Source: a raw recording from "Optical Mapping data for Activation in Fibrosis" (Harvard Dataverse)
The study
Voltage-dye optical mapping of paced atria from 7 animals (3 control, 4 with a history of persistent atrial fibrillation), each paced from four sites, to record electrical activation.

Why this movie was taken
It is one of that set, not chosen for its content: animal G19012, at least 6 months of induced persistent fibrillation (any arrhythmia shocked away before pacing), 'right' electrode (pulmonary-vein side; may not match the screen side). Filmed is the epicardium of the left atrial roof of an isolated, perfused goat heart, with di-4-ANEPPS and blebbistatin to suppress contraction. Protocol: S1 train every 500-600 ms, then one premature S2 (listed coupling 250 ms, unverified). Stimulus instants are not given; authors' analysis windows from movie start: last S1 beat 62-122 ms, S2 beat 312-392 ms. One grey panel: signal minus its first-40-ms mean, brighter = depolarised, arbitrary units, apparently already normalised per pixel, so brightness does not compare amplitude between places. Gaussian-smoothed, fixed contrast; dim areas noisy, drift and motion uncorrected. Field 17 x 17 mm, 85 µm per movie pixel. 500 frames, 2.00 ms each (4 camera frames averaged), covering 3.138-4.138 s of an 8 s recording.

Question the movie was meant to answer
Where and when does the mapped surface depolarise and recover around the paced beats, and does the pattern differ between regular and premature beats?

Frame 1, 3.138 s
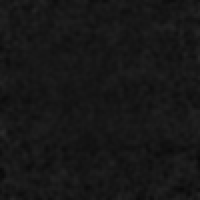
The left atrial roof is at electrical rest between paced beats, a sheet of atrial myocytes waiting for its next wavefront. Each myocyte holds its resting potential mainly through inward-rectifier potassium current. A stimulus opens sodium channels, and current through gap junctions brings neighbours to threshold, usually faster along fibres than across them. Calcium current then sustains depolarisation until potassium currents repolarise the cell and its sodium channels recover. Di-4-ANEPPS in the membranes reports this voltage, while blebbistatin blocks myosin so that contraction does not swamp it.

In this goat, months of fibrillation have probably remodelled the tissue: in other work, persistent AF shortens atrial action potentials and adds fibrosis that separates muscle bundles. The experiment asks whether a regular beat, and then a premature one arriving when some cells may be only partly recovered, cross this sheet by the same route and at the same speed.

The signal here is uniformly low, with only fine-grained noise and no coherent front or repolarising patch, as expected in diastole before the last S1 beat. Because each pixel is referenced to its own first 40 ms, this flatness cannot by itself prove full repolarisation, nor can it reveal scar.

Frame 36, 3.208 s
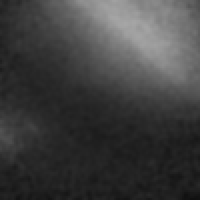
The last regular (S1) wavefront is now crossing the roof. Myocytes in one corner began to depolarise by about 3.184 s, and by 3.208 s the strongly depolarised region has spread diagonally toward the opposite corner, presumably as sodium current in each cell brings its coupled neighbours to threshold. Its sharp edge advanced only about 1.5-2 mm in the last 12 ms, roughly 0.15 m/s. That is slow for atrium, and would fit conduction across fibres or poor coupling by fibrosis, though neither is visible here.

Ahead of that edge, the tissue shows a broad, weaker rise over several millimetres. Muscle depolarising below the epicardium, or light scattered from neighbouring tissue, could produce this.

A second, separate patch has begun to depolarise at the opposite side, with much dimmer tissue between. A wave probably reached it around the field's edge or through deeper bundles, so activation is not one simple planar sweep.

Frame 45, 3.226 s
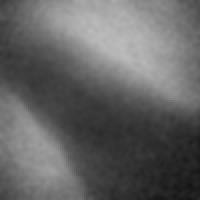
The roof is now being activated by two wavefronts spreading toward each other, with resting myocardium between them. In the second patch, excitation first raced along a narrow oblique strip, its tip advancing about 2-2.5 mm from 3.210 to 3.214 s, roughly 0.6 m/s. Myocytes beside the strip then depolarised, joining it to the patch by 3.218 s. The patch's inner border has since advanced less than 1 mm in 8 ms, about 0.1 m/s or below.

This contrast suggests a muscle bundle running along the strip: current passes readily end to end between coupled cells but poorly sideways. The original front lies nearly parallel and also advances slowly, about 2 mm in 18 ms, which strengthens the cross-fibre explanation. Fibrosis separating bundles could add to the delay, and a wave surfacing from deeper muscle could mimic fast travel along the strip.

Tissue between the fronts has brightened only slightly, perhaps from deeper activation or scattered light; the far corner beside them remains near rest.

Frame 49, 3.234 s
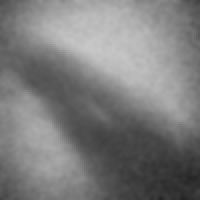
The two wavefronts keep closing on each other while a third site of excitation is just emerging in the resting muscle between them. Within the last 2-4 ms, a thin strip of myocytes about 2 mm long begins to depolarise, separated from both fronts by dimmer tissue and roughly parallel to them. Neither visible front reached it, so it was probably excited from below, where deeper muscle surfaces (an epicardial breakthrough), or along a narrow bundle whose link to the rest is hidden. Its elongated shape suggests current spreading mainly along fibres.

The tissue around it has also brightened diffusely, which favours activation underneath, though scattered light from the nearing fronts could contribute.

Both fronts advanced about 1 mm in 8 ms, near 0.12 m/s, consistent with continued cross-fibre spread. The original front moved further at its end near the far corner, around 0.2 m/s, perhaps because excitation there runs more obliquely to the fibres. The least depolarised muscle is now the end of the central band just inside that corner, at about a quarter of its own full rise. The corner itself gives a weak signal but is already about half risen, so its dimness does not mark it as the last to fire, although scattered light could advance its apparent rise.

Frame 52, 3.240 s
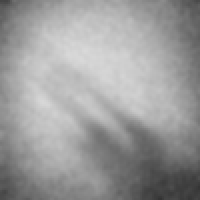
The third site has become a spreading wave, and the muscle between the two fronts is being recruited within a few milliseconds. The thin strip of depolarised myocytes lengthened from about 3 to 6-7 mm. Its tip toward the far corner advanced nearly 3 mm in 6 ms, roughly 0.5 m/s, while its sides widened at only about 0.1 m/s or less. That anisotropy strengthens the view that fibres run parallel to the strip.

At the strip's other end, a gap of about 4 mm between the fronts filled almost evenly, without a sharp edge sweeping across it. At their earlier 0.12 m/s the fronts would have needed some 15 ms to close it. Activation from deeper muscle therefore probably contributed, which supports breakthrough, though a hidden fast bundle remains possible.

The waves have largely fused there and should extinguish each other, since each meets refractory cells. Two less depolarised corridors still flank the strip, widening toward the far corner, and their wide end is the last muscle to fire, still only about half risen. The far corner beyond gives a weak signal but has reached about 80% of its own rise, so excitation is closing on this pocket from both sides.

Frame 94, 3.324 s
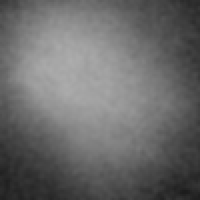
The roof has finished activating and is now repolarising. The corridors beside the strip had depolarised by about 3.248 s. The far corner gives only a small signal, as do other margins of the field, so this need not mean partial excitation. Myocytes in the corner where S1 entered had stayed near their peak since about 3.21 s and start to fall near 3.25 s, while the later-fired band declines almost from its peak, with no flat plateau. In each myocyte, potassium currents are probably overtaking calcium current, which persistent AF typically reduces. Blending of light from cells at different depths and uncorrected drift could also smooth the decline.

Recovery spreads as a gradient, without the sharp fronts of activation. Relative to each site's own peak, the second patch has fallen furthest, to about a third at 3.324 s, and the original corner to about 45%. The band's end near the far corner, though last to fire, is at about 55%, below the centre and much of the muscle crossed by the original front (about 65%); the opposite end of the band keeps nearly 75%.

Activation order alone does not explain this. Losing 30% of the signal took about 100-110 ms in muscle crossed by the original front, but only 65-70 ms in the second patch and the band's far end. Action potentials are probably shorter there; alternatively, early-fired cells may be held up by later neighbours, since in other work such electrotonic current lengthens early action potentials (PMC3792354). If a stimulus arrived now, sodium-channel availability would probably differ between these regions.

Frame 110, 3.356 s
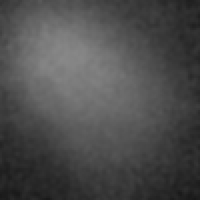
The roof is recovering from the regular beat, and the strongest remaining depolarisation is retreating into one island of myocytes at the end of the central band farthest from the far corner, where the original front met it. The island fades steadily, losing roughly a quarter of its signal in 32 ms, to nearly 60% of its peak. The rest is not yet at rest: the original corner and second patch keep about a fifth to a quarter of their peak, and the broad muscle crossed by the original front about 40%. Inward-rectifier current probably begins to speed the return to rest, progressively freeing sodium channels from inactivation.

The other end of the band fired several milliseconds after the island yet reaches half of its peak more than 30 ms sooner, so activation order cannot explain this lag. Longer action potentials at the island could, although baseline drift, motion or deeper muscle might prolong its signal. The muscle crossed by the original front also took about 135 ms to fall by half, against about 90 ms at the band's far end. The island therefore seems to be last because it shares that side's long action potentials and fired later than most of it.

No new front appears, as expected almost 100 ms before the S2 analysis window. If the island remains the last to recover, it is where a premature wave would most likely slow or block.

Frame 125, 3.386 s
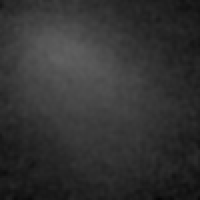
The island of late-recovering myocytes is still repolarising in place. Its signal falls by more than a third in 30 ms and its centre hardly moves, so each cell is probably returning to rest on its own time course. The surviving ridge stays elongated parallel to the presumed fibres. This would fit stronger coupling along bundles evening out recovery lengthwise, although the original strip of activation could leave the same shape.

The decline has steepened: the island now loses about 0.7% of its peak per millisecond, roughly double its rate early in recovery. In a single myocyte, inward-rectifier current usually speeds the last part of repolarisation, and this probably shows that phase, blurred where the signal blends cells recovering at different times and depths.

The flanks keep recovering too. The original corner, the second patch and the muscle crossed by the original front each lose about half or more of what they held at 3.356 s, leaving about 10% at the outer corners and 20% nearer the island, which itself keeps about 36%.

No wavefront has entered. With about 65 ms until the S2 analysis window, the sheet is still unevenly recovered, so sodium-channel availability may also be uneven.

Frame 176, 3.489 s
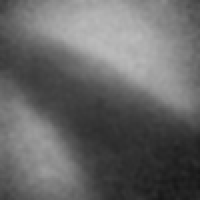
The premature (S2) beat is now crossing the roof in much the same pattern as S1. The late island faded to near its diastolic signal before the new wave arrived, so the recovery difference narrowed more than I had feared, although sodium channels can recover later than voltage. Myocytes in the original corner began depolarising around 3.439 s, roughly 255 ms after the S1 onset there, which fits the listed 250 ms coupling.

That front is again slow, about 0.15 m/s at first, then 1.5-2 mm in 18 ms (about 0.1 m/s), close to S1. A second patch and oblique strip had appeared on the opposite side by 3.471 s and fused by 3.489 s. This repetition favours fixed fibre architecture and hidden entry routes over chance refractoriness.

The first front now borders the former island without visible block. No separate third strip is evident, though S1's appeared about this long after onset; its breakthrough may be delayed, or absent.

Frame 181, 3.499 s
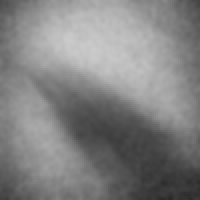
The premature wave is closing in from both sides, and a third site of excitation now seems to be emerging between the fronts. By 3.499 s a faint oblique strip of myocytes, about 2-3 mm long, begins to depolarise just ahead of the second front. If this is S1's breakthrough, it is delayed, not absent: about 58-60 ms after corner onset against about 50 ms for S1. Partly recovered sodium channels could slow its hidden route, though the strip is only weakly set off from the second front and might be that front's own leading edge.

The original front has advanced about 1.5-2 mm in 10 ms (0.15-0.2 m/s), so it is not slowing at the former island. The second front creeps below 0.1 m/s, consistent with cross-fibre spread. At one end the fronts have nearly met, as muscle between them brightens diffusely, again suggesting deeper activation, although scattered light could contribute. As in S1, the least depolarised muscle is the end of the central band just inside the far corner, at about a quarter of its own rise. The weakly signalling corner itself is already past half.

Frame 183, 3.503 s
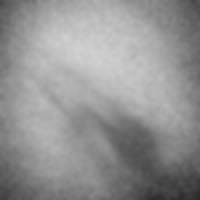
The premature wave is now exciting almost all the muscle between the two fronts, too fast for those fronts alone. A corridor about 3-4 mm wide depolarised broadly within 4 ms, whereas at 0.1-0.2 m/s each front would have covered less than 1 mm. The filling ran from the earlier-activated end toward the far corner, leaving a shrinking wedge of less depolarised myocytes just inside it. Activation surfacing from deeper muscle, or fast spread along fibres, probably drives it, as in S1.

The third strip has strengthened, and a thin, less depolarised seam still separates it from the second front. This favours a separate breakthrough over that front's leading edge. It lies about 2 mm nearer the second front than S1's strip did, so it may not be the same one. The comparable stage came about 56 ms after corner onset in S1 and about 64 ms now, which fits modest slowing without block.

Other narrow seams lie parallel to the presumed fibres. They may mark weakly coupled bundle borders, perhaps fibrotic, or lines where waves meet; neither is proven here.

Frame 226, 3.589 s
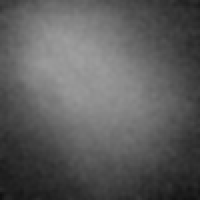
The premature beat has fully activated the roof and is now repolarising. By 3.517 s the wedge and the narrow seams had depolarised; the far corner stays dim, but it has reached its own small peak. The seams therefore contain excitable muscle that fires late and are not inert scar, though fibrosis between bundles could still cause the delay. The signal peaks about 7-10% lower than in S1 along the central band and only 2-4% lower where the original front ran. Partly recovered sodium or calcium current could cause this.

The signal then fades smoothly. Relative to each site's own peak, the second patch is again lowest, at about a quarter, followed by the original corner at about a third. The wedge fired last yet is already below half, while the centre and the muscle crossed by the original front keep nearly 60%, and the band's opposite end, S1's late island, keeps about two thirds. Recovery therefore does not simply follow activation order. Regional action-potential duration, probably set by differing calcium and potassium currents and by current from neighbouring cells, seems to matter more, although drift or deeper muscle could contribute.

No new front appears, so S2 has not triggered visible re-entry so far, despite uneven recovery.

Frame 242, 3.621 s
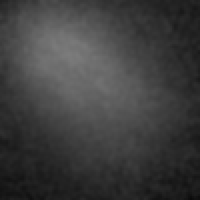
The roof is recovering from the premature beat, and the most depolarised myocytes are again an island at the same end of the central band as after S1. The island loses roughly a quarter of its signal in 32 ms, much like S1's at a similar stage. The band's end near the far corner falls proportionally further, by about half. The second patch is close to its lowest level, but the muscle crossed by the original front still holds about a third of its peak.

The island's end of the band filled before the far end in S2, yet it recovers after it: it has not quite halved about 130 ms after firing, whereas the far end halved in under 90 ms. Longer local action potentials therefore probably outweigh activation order. Weaker repolarising potassium current or stronger calcium current could cause this. Muscle crossed by the original front also needed 130-140 ms to halve, so long action potentials belong to that whole side and are not special to the island. Because the island recurs in two beats, random drift is a less likely explanation, but beat-locked motion or signal from deeper muscle could repeat too.

No new wavefront appears about 180 ms after S2 reached the original corner, so recovery remains uneven without visible re-entry. Excitability is probably returning first in the second patch.

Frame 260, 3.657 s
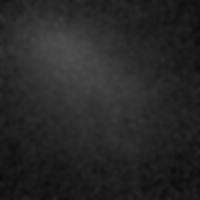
The myocytes of the late island are now about three quarters of the way back to rest after the premature beat. Their signal roughly halves in 36 ms without the island's centre moving, so they are probably repolarising in place, each mainly on its own time course. The second patch is almost at rest. The muscle crossed by the original front falls too, from about a third of its peak to little more than a tenth. Sodium-channel availability is therefore probably evening out across the roof, although channel recovery can trail voltage.

What remains is a faint ridge parallel to the presumed fibres, fading toward the far corner, much as after S1. This repetition supports a fixed regional difference in action-potential duration, with the same caveats about deeper muscle and beat-locked motion. The island's decline is at its steepest in this interval, about 0.6-0.7% of its peak per millisecond against nearly 0.4% early in recovery. This fits inward-rectifier current speeding the final return, blurred where each pixel blends cells recovering at different times.

No wavefront appears by about 218 ms after S2 reached the original corner, so the window for re-entry through uneven refractoriness is probably closing.

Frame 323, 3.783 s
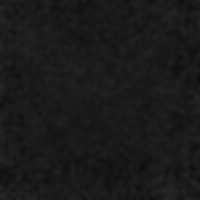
The myocytes of the late island have finished repolarising, and the roof is again at electrical rest. Their residual signal roughly halves in the first 22 ms and is barely distinguishable by 3.719 s. From 3.741 s, about 300 ms after S2 reached the original corner, no island or ridge stands out. The decline slows into a tail, as expected if each pixel blends myocytes finishing at different times or depths. Inward-rectifier current probably now holds the cells at rest, and sodium channels have probably largely recovered.

The sheet returns to nearly the level it had before S1, so net drift over the two beats was small and probably did not create the island. The flanks rise very slightly as the island fades, so a small motion artefact may have exaggerated the earlier contrast.

No wavefront appears through 3.783 s: in this field, one premature beat left uneven recovery but triggered no visible re-entry. Activity beyond it remains unseen.

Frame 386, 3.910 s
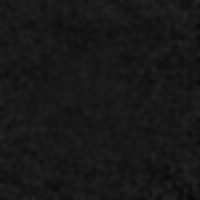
The roof's myocytes stay at electrical rest throughout this interval: no front, patch or ridge appears by 3.910 s, about 470 ms after S2 reached the original corner. The only changes are fine noise and slight field-wide flicker, with no spread from one region to another, so they do not indicate excitation.

This longer silence adds to the evidence against re-entry, because a circuit crossing this field would probably have returned by now. It also shows no spontaneous ectopic or sinus beat capturing the roof. Atrial working myocytes normally have little pacemaker current, and in other work persistent AF increases inward-rectifier current, which would help hold them at rest. Calcium leak can cause delayed afterdepolarisations in such tissue. None visibly reached threshold here, though small ones could be lost in the noise. The sheet is probably fully excitable again, but only another stimulus would test that.

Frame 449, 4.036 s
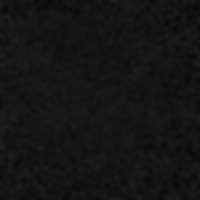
The roof's myocytes remain at electrical rest through 4.036 s, now almost 600 ms after S2 reached the original corner, with no front, patch or ridge emerging from the noise. The whole field flickers slightly and ends marginally dimmer. This change is shared across regions and does not spread, so lamp fluctuation or slow drift explains it better than hyperpolarisation of the cells.

The silence has now outlasted the regular 500-600 ms pacing interval, or nearly so. The next paced beat has therefore not arrived, either because pacing pauses after S2 or because a stimulus has yet to reach this field. Without stimulus times, the absence of a beat cannot be read as failed capture. Nor has any intrinsic pacemaker activated the roof in this pause, which suggests that any escape rhythm is slower than the pacing, or does not reach this field. Re-entry following S2 looks still less likely here.

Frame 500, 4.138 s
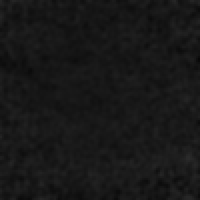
The roof's myocytes remain at rest to the end of the movie, about 700 ms after S2 reached the original corner, and no front or patch forms. The last frame is slightly brighter across the field, a little more toward one edge. This change is close to the earlier flicker and has no later frame to confirm it, so it is probably lamp noise or drift. Light from a wave just outside the field cannot be excluded.

The silence now exceeds the 500-600 ms regular interval, so pacing probably paused after S2, although failed capture remains possible without stimulus times.

Over the whole movie, S1 and S2 followed much the same route: two slow fronts, plus probable breakthrough between them, reached modestly later in S2. Both beats left the same late-recovering island without visible re-entry. Fixed muscle architecture and regional action-potential differences probably dominate, but fibrosis's share cannot be read from voltage alone.

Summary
Atrial myocytes pass excitation through gap junctions, using sodium current to fire, while calcium and potassium currents set how long each cell stays depolarised. The roof rested until the last S1 beat entered one corner near 3.184 s. A second wave appeared opposite by about 3.208 s. Both fronts crept at about 0.1-0.15 m/s, while narrow strips advanced at 0.5-0.7 m/s, probably along fibres or by breakthrough from deeper muscle. A third strip arose between them from 3.234 s, and nearly the whole sheet had fired by 3.248 s. Recovery was graded and ended in an island at one end of the band between the fronts.

S2 entered the same corner near 3.439 s and repeated the two-front pattern. A third site emerged near 3.499 s, and activation was nearly complete by 3.51 s. The same region again recovered last, fading by about 3.72-3.74 s. The roof then stayed at rest to 4.138 s, with no visible re-entry.

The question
The movie answers partly. Both beats enter at one corner, gain a second front opposite and fire last at the end of the central band just inside the far corner (half-risen near 3.240 and 3.503 s). The corner itself is dim, but relative to its own weak signal it rises several milliseconds earlier. Half-rise spreads over about 50 ms in S1 and 60 ms in S2, so the premature beat is modestly slower, without visible block. The third S2 site lies about 2 mm nearer the second front and may not be the same breakthrough. Recovery ends in the same region after both beats (3.386 and 3.657 s). Unknown stimulus times, depth blending and uncorrected drift and motion limit exact times.

For scale, this field fired within about 8-12 ms in two control goats paced from the same-named electrode, and within about 30 ms in another goat with persistent AF. Action potentials here were not clearly shorter than in those controls (70% duration about 140 ms, against roughly 140 and 100 ms). Slow, multi-front activation is therefore the clearer difference, though so few animals cannot tie it to fibrosis.

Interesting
First, the island fires before the far end of the band yet recovers more than 30 ms after it. Falling to half takes about 135 ms at the island, but about 90 ms in the second patch and the band's far end. The whole side crossed by the original front has similarly long action potentials, so the island is probably last because it combines these with later firing (moderate confidence, because motion, deeper muscle or current from later neighbours could mimic or cause it). Ratiometric mapping and microelectrode recordings across this border, with pacing reversed, would test it.

Second, the third site apparently shifts between beats. Prematurity may change which connection from deeper muscle wins, through partly recovered sodium channels or changed arrival times (low confidence from one pair of beats). Repeated S2 beats at several couplings, with simultaneous endocardial mapping, would show whether the shift is reproducible.

Third, narrow seams lie between waves and fire late in both beats, overlapping only in part. They could be weakly coupled or fibrotic bundle borders, or simply collision lines (low to moderate confidence). Pacing from the other sites would separate these: structural borders should delay waves at fixed places, while collision lines should move. Registered histology for collagen, connexins and fibre direction could then identify the cause.

